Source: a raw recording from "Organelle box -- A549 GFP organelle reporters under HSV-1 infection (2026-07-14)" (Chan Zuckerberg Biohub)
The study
Live A549 human lung adenocarcinoma cells, each well carrying one GFP-tagged organelle marker, are filmed uninfected or infected with mCherry-tagged herpes simplex virus 1 (MOI 3) on a spinning-disk confocal.

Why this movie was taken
It is one field of an uninfected control, well A3, one of 18 control fields set beside 32 infected ones. Top left: GFP reporter, labelled ATG101 (autophagosome formation sites). That name is doubtful: the pattern matches EDC4 (P-bodies) on the archive's other plates, so two lines may have been swapped. Top right: label-free phase, one plane. Bottom left: the virus's mCherry channel, one plane; no virus was added here. Bottom right: Hoechst (DNA), one plane. Seven frames, at 0, 3, 6, 9, 12, 15 and 18 h after virus was added to the infected wells; 0.351 µm per pixel. GFP is a maximum projection that may not span the cells' whole depth. Fluorescence is shown at gamma 0.7 with fixed contrast, and the brightest parts can saturate. Bleaching, drift and focus are uncorrected. Cells can move, divide or detach unseen between frames. The field was not chosen for any event.

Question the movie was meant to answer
Without virus, do the GFP pattern, the cells and their nuclei change over 18 h, and if so how?

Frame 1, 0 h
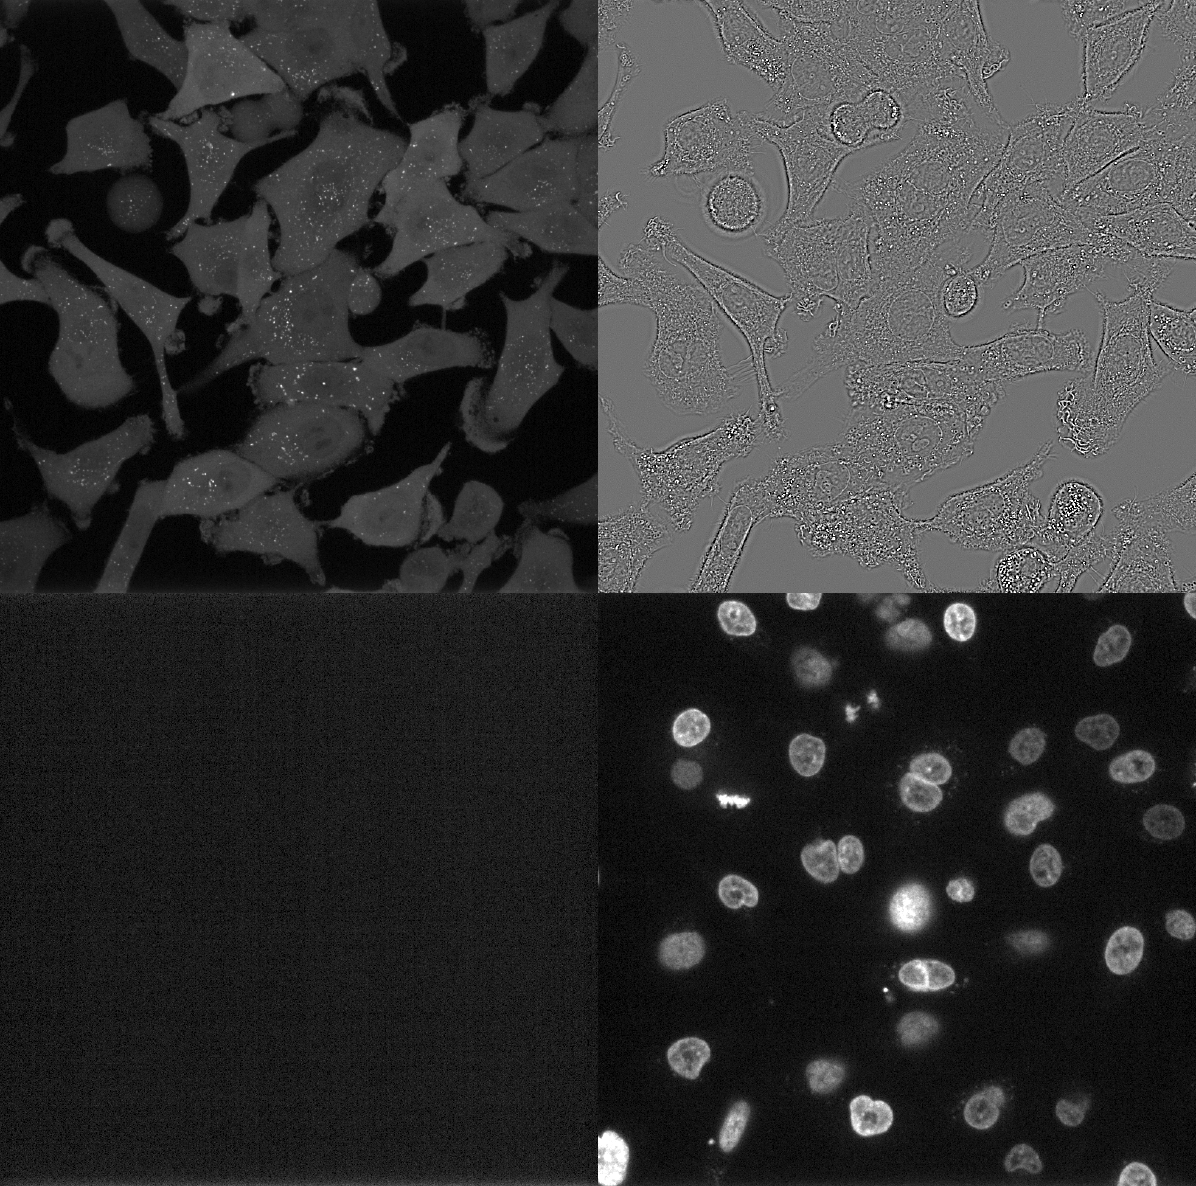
These A549 cells are an uninfected, proliferating lung carcinoma population, the baseline for judging HSV-1 effects. Their GFP reporter has an uncertain identity. ATG101 belongs to the ULK1 complex that starts autophagosomes, and in well-fed cells it is expected to be mostly diffuse. EDC4 is a scaffold of the mRNA-decapping machinery and concentrates in P-bodies, condensates that form without stress. Here most interphase cells hold a diffuse cytoplasmic pool plus discrete puncta, from a few to dozens per cell. That fits EDC4 somewhat better, but this frame cannot settle it.

The cells are spread and touching, but almost half the substrate is still bare, so there is room to move and divide. Division is under way: a rounded cell at the left carries a metaphase plate edge-on, and a dumbbell-shaped cell near the top is in late anaphase or telophase, its furrow pinching between two compact chromosome masses. The metaphase cell keeps a cluster of a dozen or more small puncta, while the telophase cell has only a few. P-bodies marked by Dcp1a vanish around nuclear envelope breakdown in U2OS cells [PMC3534667], and autophagy is repressed in mitosis too [PMC7138195], so neither candidate readily predicts a punctate metaphase cell. Several closely paired nuclei may be binucleate cells or recent daughters. A small rounded cell with a compact nucleus near the centre could be dying or loosely attached. The mCherry channel shows only background, as expected without virus.

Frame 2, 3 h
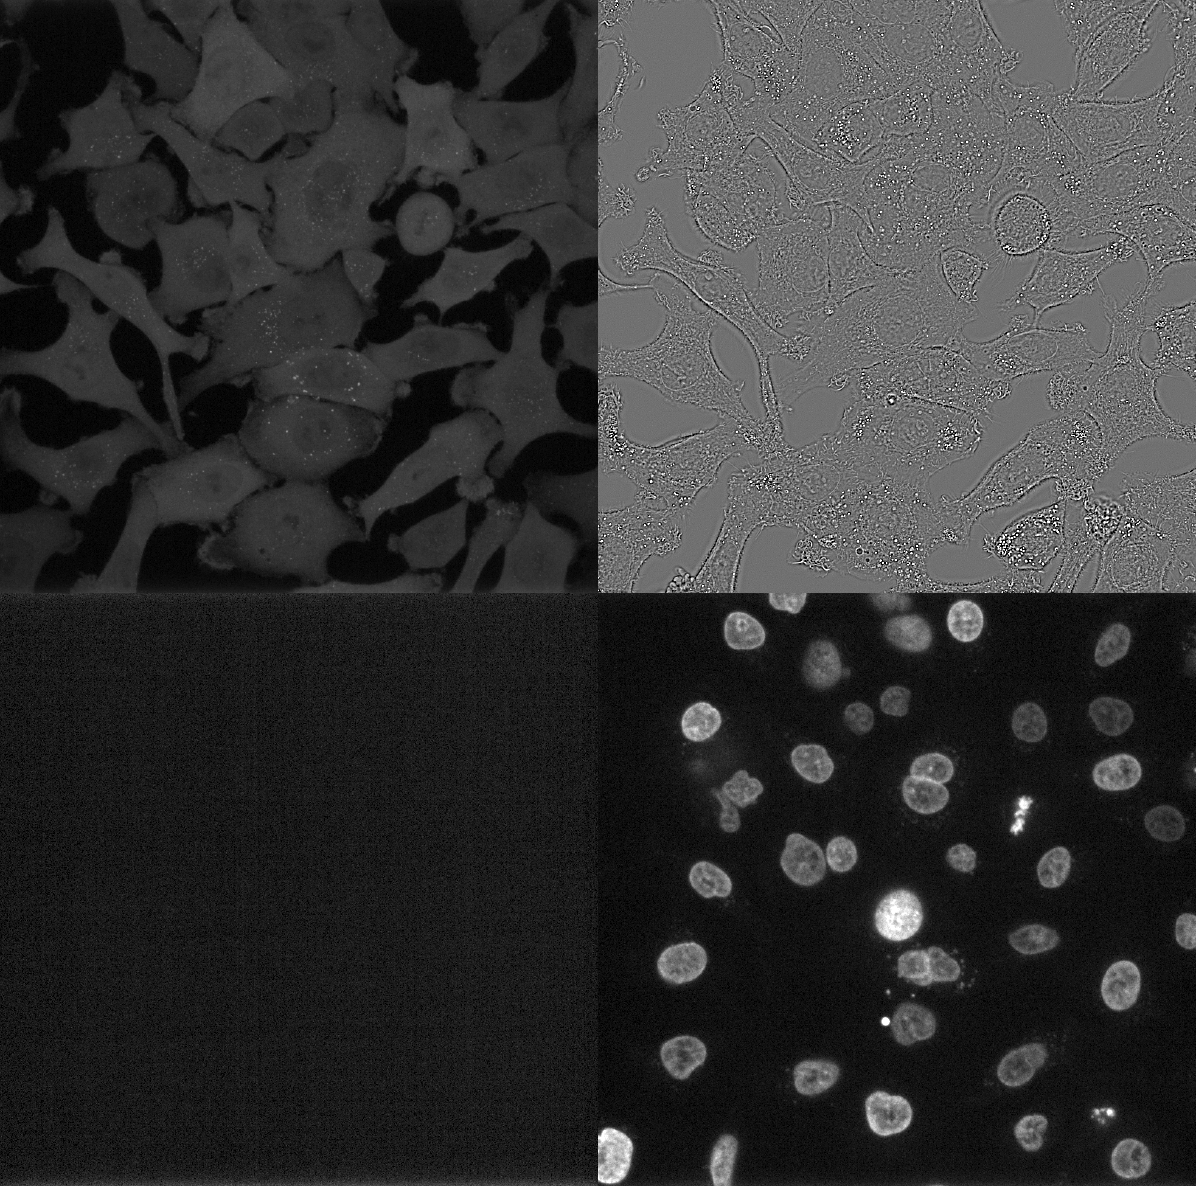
The population keeps dividing and spreading, and cells leaving mitosis are flattening back onto the substrate. The telophase cell near the top has become two spread daughters with small, decondensed nuclei and a visible border between them. The metaphase cell at the left has also flattened, but a lobed nucleus and a smaller, elongated one lie within what looks like one outline, suggesting missegregation or unfinished cytokinesis.

The main GFP change is that puncta have disappeared from most interphase cells: roughly a quarter of the 0 h number still stands out from the local diffuse pool, mainly in a central group. The diffuse pool dimmed by only about 15%. Bleaching alone should dim puncta and pool together, so it does not explain the lost contrast, and the sharp puncta left in the central cells argue against a general loss of focus. Real dissolution as the cells spread is probable. Right of centre, a cell that carried puncta at 0 h has rounded up with a metaphase plate and only a few weak puncta. Since its interphase neighbours lost puncta as strongly, this loss cannot be assigned to mitotic entry.

The small central cell I thought might be dying has spread with its nucleus intact, arguing against death. Near the lower right, brightly fragmented DNA beside a shrunken, granular cell probably marks apoptosis, without virus.

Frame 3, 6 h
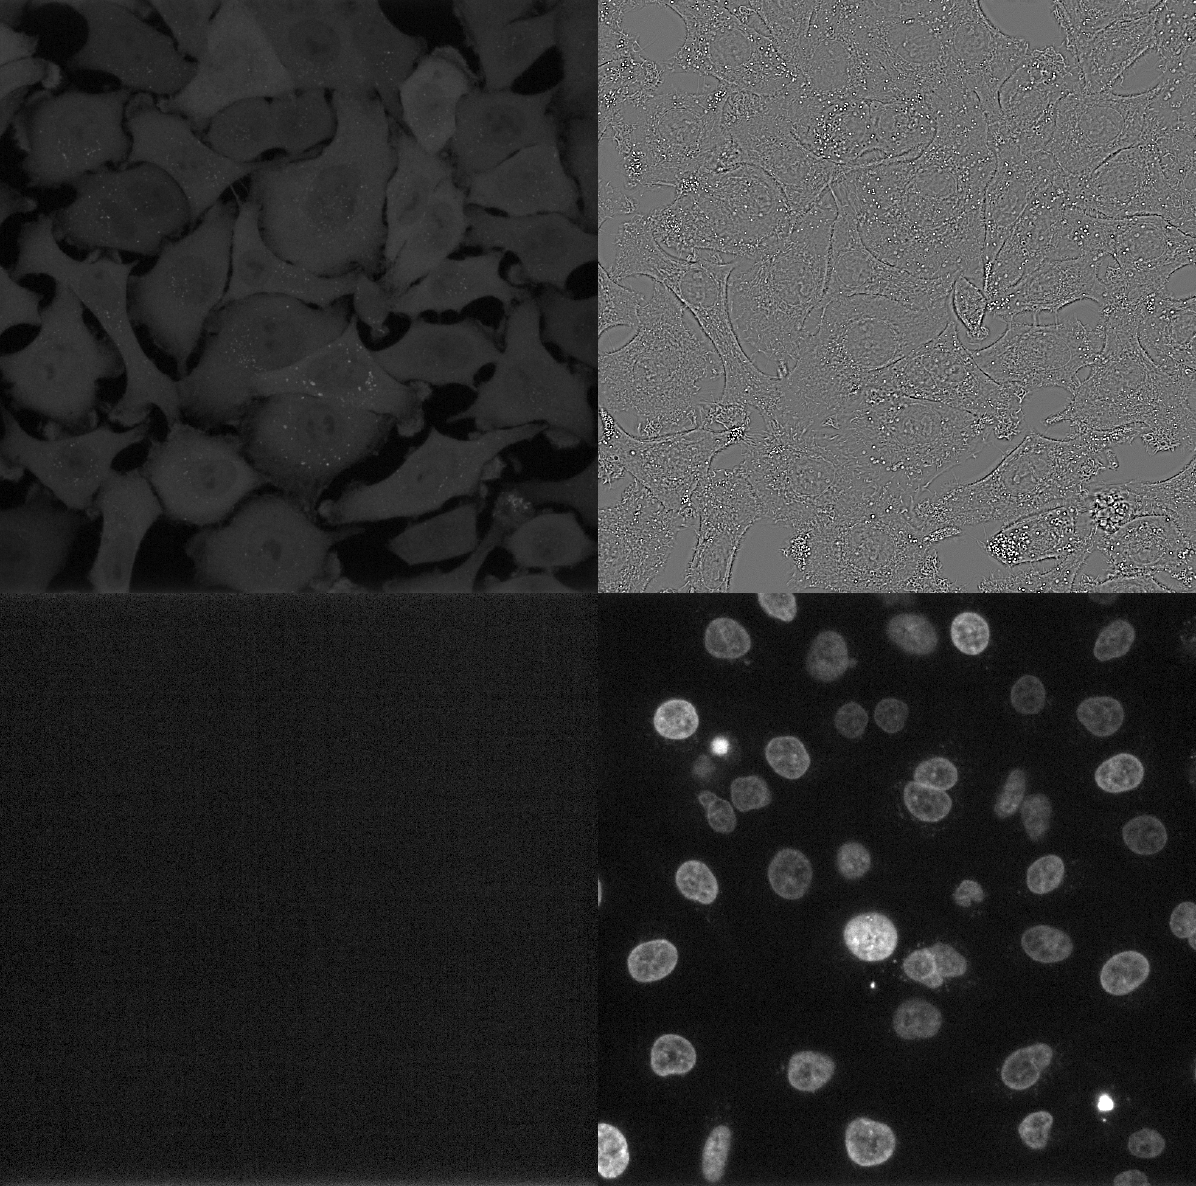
The population goes on dividing and spreading, closing much of the bare substrate without virus; cells now cover over three-quarters of the field, up from just over half at 0 h. The metaphase cell right of centre has left mitosis: two slim, dim, decondensed nuclei lie side by side in flattened cytoplasm, so segregation succeeded. Near the lower right corner, two small nuclei replace one, probably an unseen division. The flawed division at the left still has two nuclei within what looks like one outline, one of them budded, so failed cytokinesis remains possible. The pair near the top is pressed into a smooth common outline with only a faint line between the nuclei; since a border showed at 3 h, these are most likely abutting sisters.

Puncta have thinned a little further except in two central cells, and the diffuse pool has dimmed by another fifth across the field. That even dimming could come from bleaching or focus, and it hides weak puncta, so further dissolution is not established at this step. The reporter remains unidentified.

The apoptotic DNA at the lower right has become one compact mass in a blebbed remnant, fitting late apoptosis. A new condensed body at the upper left is probably dead-cell debris, since neighbouring nuclei are all accounted for.

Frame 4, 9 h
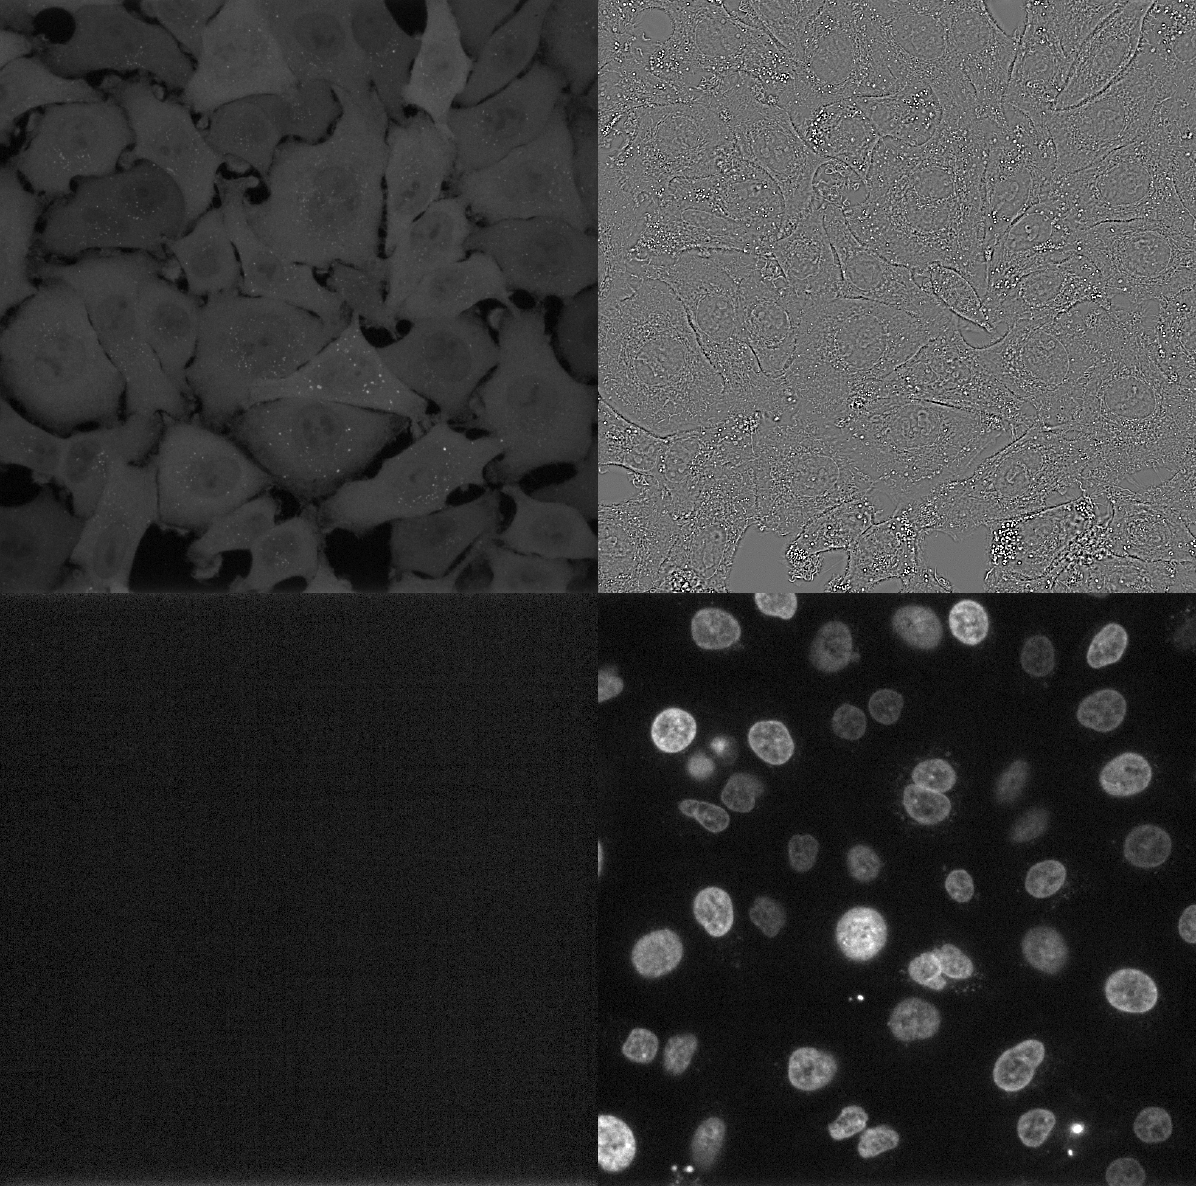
Proliferation remains the main process, and at least three cells have each given way to a pair of smaller nuclei: one left of centre, one toward the lower left and one at the lower edge. Mitosis itself fell between frames. The left-of-centre daughters already lie well apart in separate bodies, while those at the lower edge are still close and flank newly bare substrate, as expected when a parent rounds up and its daughters have yet to respread.

The sisters from the earlier metaphase cell right of centre have moved farther apart. The pair near the top shows a clear boundary between two lobes, so its cytokinesis succeeded. The flawed division at the left keeps its budded nucleus.

The diffuse GFP pool is about 40% brighter than at 6 h, by nearly the same factor across the field. Such a uniform step is more likely a change in focus or illumination than new protein in every cell, and it shows that the earlier dimming was not mainly bleaching. Puncta have not rebounded in step: about as many as at 6 h stand out from the brighter pool. They persist in the central cells and stand out more in a neighbour to their lower right, where renewed condensation is possible. The reporter remains unidentified. The lower-right apoptotic DNA now lies as two or more smaller remnants.

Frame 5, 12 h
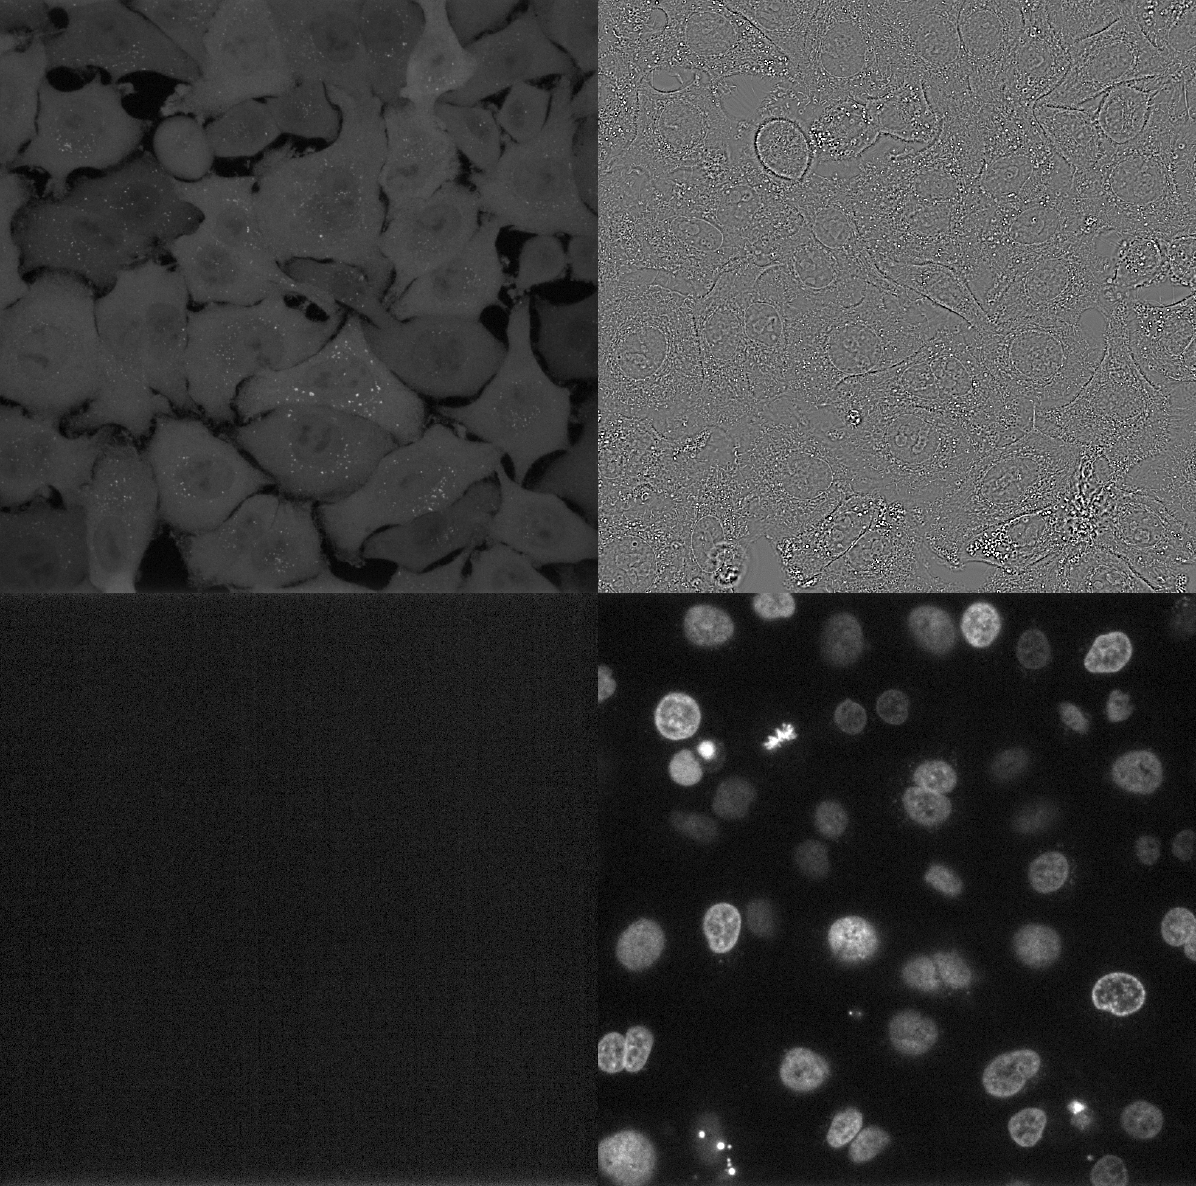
Cells keep entering and completing mitosis without virus. In the upper left, a previously flat cell has rounded up with its chromosomes on a metaphase plate. Its GFP is almost wholly diffuse, but it held few puncta at 9 h, so there was little to lose. Near the upper right and at the right edge, single nuclei have each given way to two smaller ones. The right-edge daughters are still rounded and probably divided more recently. The lower-edge sisters have respread over much of the substrate bared at 9 h.

Farther right, a nucleus now shows clumped, rim-rich chromatin while its cell has drawn into a narrow, spiky shape; prophase or early apoptosis could explain this. The two nuclei of the flawed division at the left lie farther apart than at 9 h but still seem to share one outline, though blur hides the bud. At the lower edge, beads of condensed DNA in a granular remnant lie beside an elongated cell whose own nucleus is intact, probably a second cell death.

Puncta are more conspicuous in the central cell, its lower-right neighbour and several others, and about half again as many stand out from the diffuse pool as at 9 h. The pool is also back near its 0 h brightness. Both weaken bleaching as the cause of the earlier fading, but focus or renewed condensation remain possible.

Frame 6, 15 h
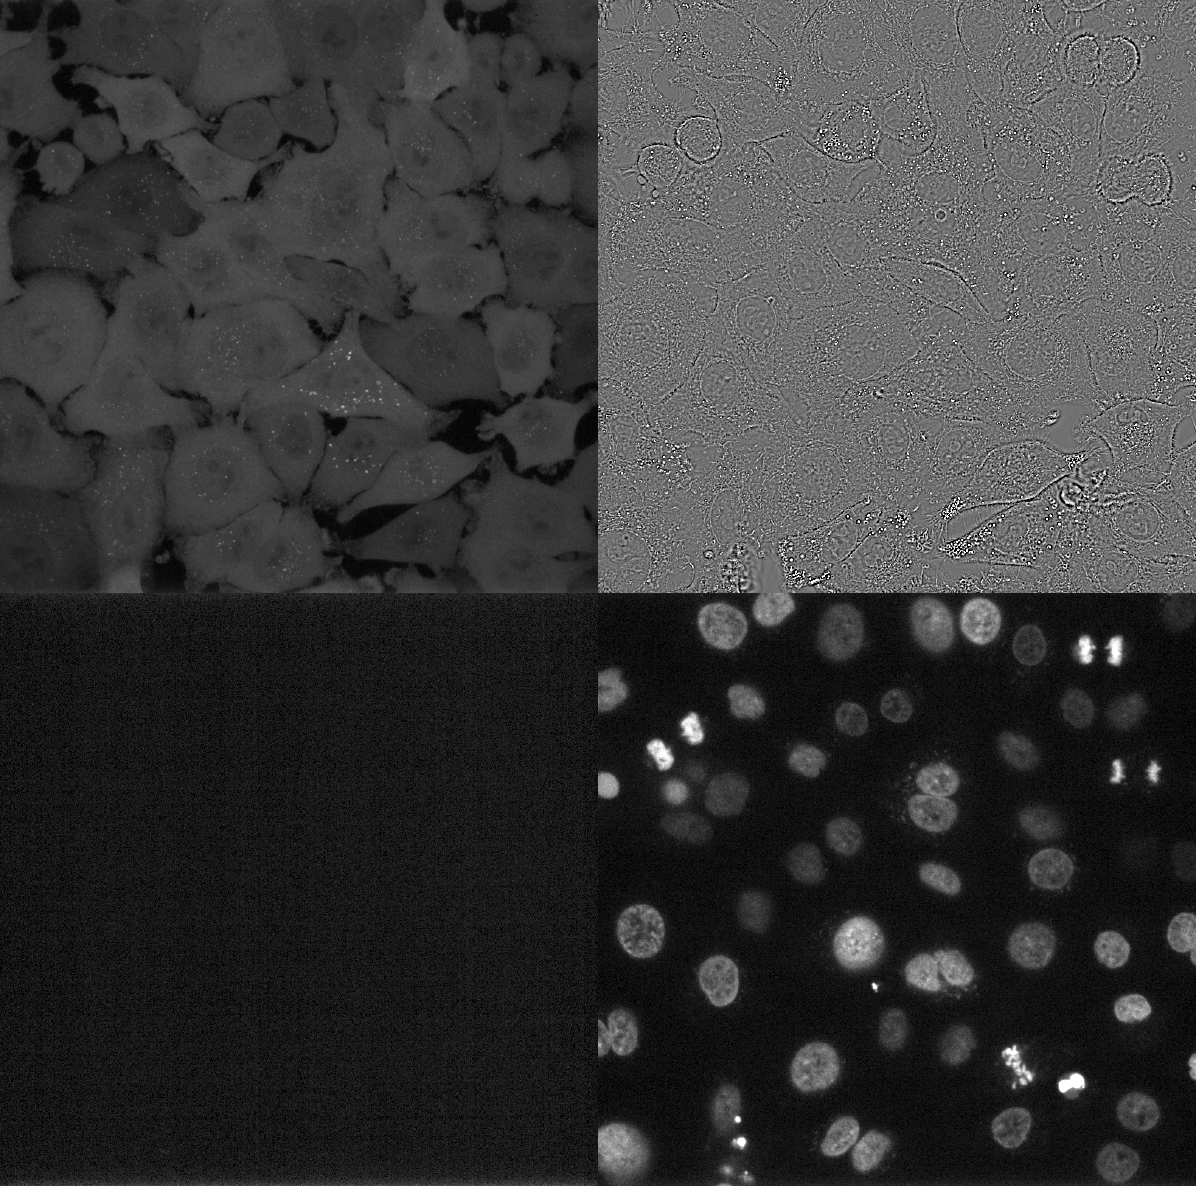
Division has become especially frequent: three cells that were flat at 12 h are now separating compact chromosome masses, one in the upper left and two near the right edge, in rounded or dumbbell-shaped bodies with mostly diffuse GFP. The right-edge cell still shows a few faint puncta. The earlier metaphase cell has produced two spread daughters well apart, so three hours suffices for anaphase, cytokinesis and respreading.

The nucleus with rim-rich chromatin has also given way to two nuclei in separate cells, so that was probably prophase rather than apoptosis. Below the central cell, one nucleus has been replaced by two. The right daughter holds prominent puncta, which either re-formed quickly, as known for P-bodies, or were never fully lost; its mitosis went unseen.

The formerly punctate lower-right neighbour now has scattered, condensed chromatin. Puncta ring the chromosomes, weaker and probably fewer than at 12 h but clearly present. Prometaphase with misaligned chromosomes would explain the chromatin, but the elongated body leaves apoptosis open. If it is mitosis, the reporter's condensates can persist into it. The flawed division's two nuclei have not moved measurably since 12 h, but the cytoplasm around them now differs in GFP brightness, hinting at two cells and weakening my claim of failed cytokinesis.

